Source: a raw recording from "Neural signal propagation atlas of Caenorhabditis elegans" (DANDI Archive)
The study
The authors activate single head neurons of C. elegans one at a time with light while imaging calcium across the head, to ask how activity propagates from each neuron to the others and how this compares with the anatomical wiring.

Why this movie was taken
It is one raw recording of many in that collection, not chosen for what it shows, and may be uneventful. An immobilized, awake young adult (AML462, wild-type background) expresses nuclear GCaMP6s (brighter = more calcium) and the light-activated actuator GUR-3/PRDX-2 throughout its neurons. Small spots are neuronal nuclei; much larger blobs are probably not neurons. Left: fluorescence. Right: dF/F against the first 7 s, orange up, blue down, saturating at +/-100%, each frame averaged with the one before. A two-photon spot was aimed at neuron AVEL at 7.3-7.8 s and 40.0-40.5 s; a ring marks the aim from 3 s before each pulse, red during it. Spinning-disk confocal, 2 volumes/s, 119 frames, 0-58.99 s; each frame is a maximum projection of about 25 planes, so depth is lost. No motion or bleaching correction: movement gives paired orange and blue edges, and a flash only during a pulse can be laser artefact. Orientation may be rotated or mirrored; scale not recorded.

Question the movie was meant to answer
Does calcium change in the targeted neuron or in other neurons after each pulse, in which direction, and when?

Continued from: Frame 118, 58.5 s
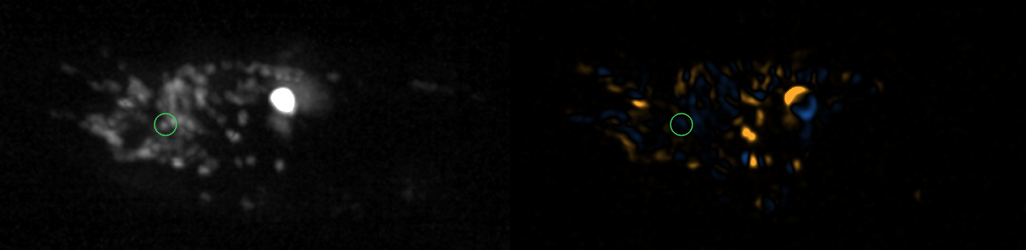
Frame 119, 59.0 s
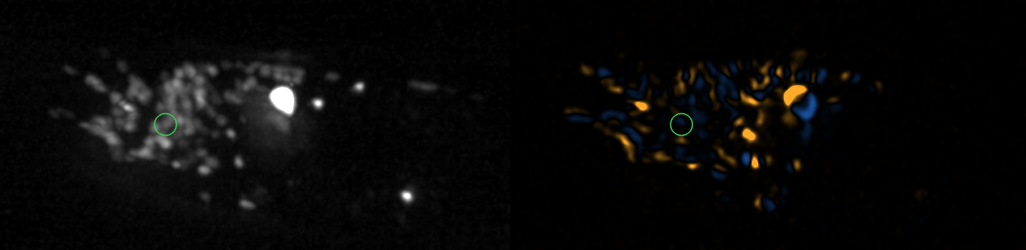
The head circuit ends without a new evoked response. AVEL stays near its level just before the second pulse, 18.5 s after it, and no group is newly recruited. The head muscles probably hold the tension they regained at 58.5 s, since the large body keeps almost the same displaced position; paired rises and falls look stronger across the anterior ganglia mainly because the averaged dF/F now holds two displaced volumes.

The two touching nuclei between AVEL and the large body remain strongly raised and merge again in the dF/F. The small pair ahead of AVEL and the touching nuclei's neighbour toward the large body both regain some excess, but this follows the movement and is not clear calcium.

The isolated nuclei behind the large body reappear at full brightness within one volume, far faster than a typical nuclear GCaMP6s rise. This again fits alternating depth coverage rather than firing, and leaves the sustained activity most simply spontaneous.

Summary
In this immobilized, awake worm, head neurons exchange signals through chemical synapses, gap junctions and peptides, and nuclear GCaMP6s reports their calcium with a lag of seconds. AVEL, a premotor interneuron thought to promote reversal (PMC3788333), was quiet before stimulation. After the first pulse (7.3-7.8 s) its calcium rose by 8.0 s, held 30-40% above baseline to about 14 s and was back by about 24 s, then drifted 15-20% lower. After the second (40.0-40.5 s) it rose by a similar amount, about 30% of its starting brightness, and returned to its pre-pulse level by about 50-51 s.

One small nucleus well behind AVEL brightened several-fold within about a second of each pulse and faded within 5-6 s. Other neurons followed their own course. Two anterior nuclei were climbing before the first pulse; one, in the small pair ahead of AVEL, peaked near 23-25 s and brightened again from 46 s. Two touching nuclei between AVEL and the large body and their neighbour rose at 17-20 s; the two touching nuclei declined before the second pulse, and all three climbed again from 49 s. A border nucleus had a brief event peaking near 16.5 s. Head muscles probably tightened and eased repeatedly from 10.5 s, so many widespread changes were displacement.

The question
Yes, for AVEL and probably one other neuron. AVEL's calcium rose after both pulses and outlasted the light by about 10 s or more, which argues against laser artefact. The small nucleus behind it rose at 8.5-12.5 s and 40.5-44.5 s, at both depth coverages and before the head moved; a link to AVEL is likely, but two trials cannot show whether it is direct. The nucleus touching AVEL rose weakly after both, but blur or stray light could explain that. The pair, the touching nuclei and the border nucleus were already active, rose late or did not repeat. No neuron fell convincingly after both pulses, though weak inhibition could be hidden.

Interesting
1. The small nucleus well behind AVEL responds to both pulses, faster and more briefly than AVEL's own signal. It may be a synaptic or electrically coupled target, perhaps a motor neuron. I am fairly confident of the timing, but not of the identity or route. Identify it by NeuroPAL, repeat many real and off-target pulses, and test innexin and transmitter-release mutants.

2. The two touching nuclei and their neighbour rise together twice (17-20 s and 49-53.5 s), about 10 s after each pulse. They may be coupled, share a spontaneous rhythm or receive slow signals from AVEL. I am fairly confident of real calcium, but not of its cause. Record longer without stimulation using motion-corrected traces, vary the pulse interval, and test *unc-31* mutants.

3. The head shifts about 3-4 s after each pulse begins (10.5 s and 44.0 s). AVEL could be engaging motor output through its reversal circuit, but many shifts came without light, so confidence is low. Compare shift timing across many real, sham and off-target pulses, ideally with muscle calcium imaging and with AVE silenced.

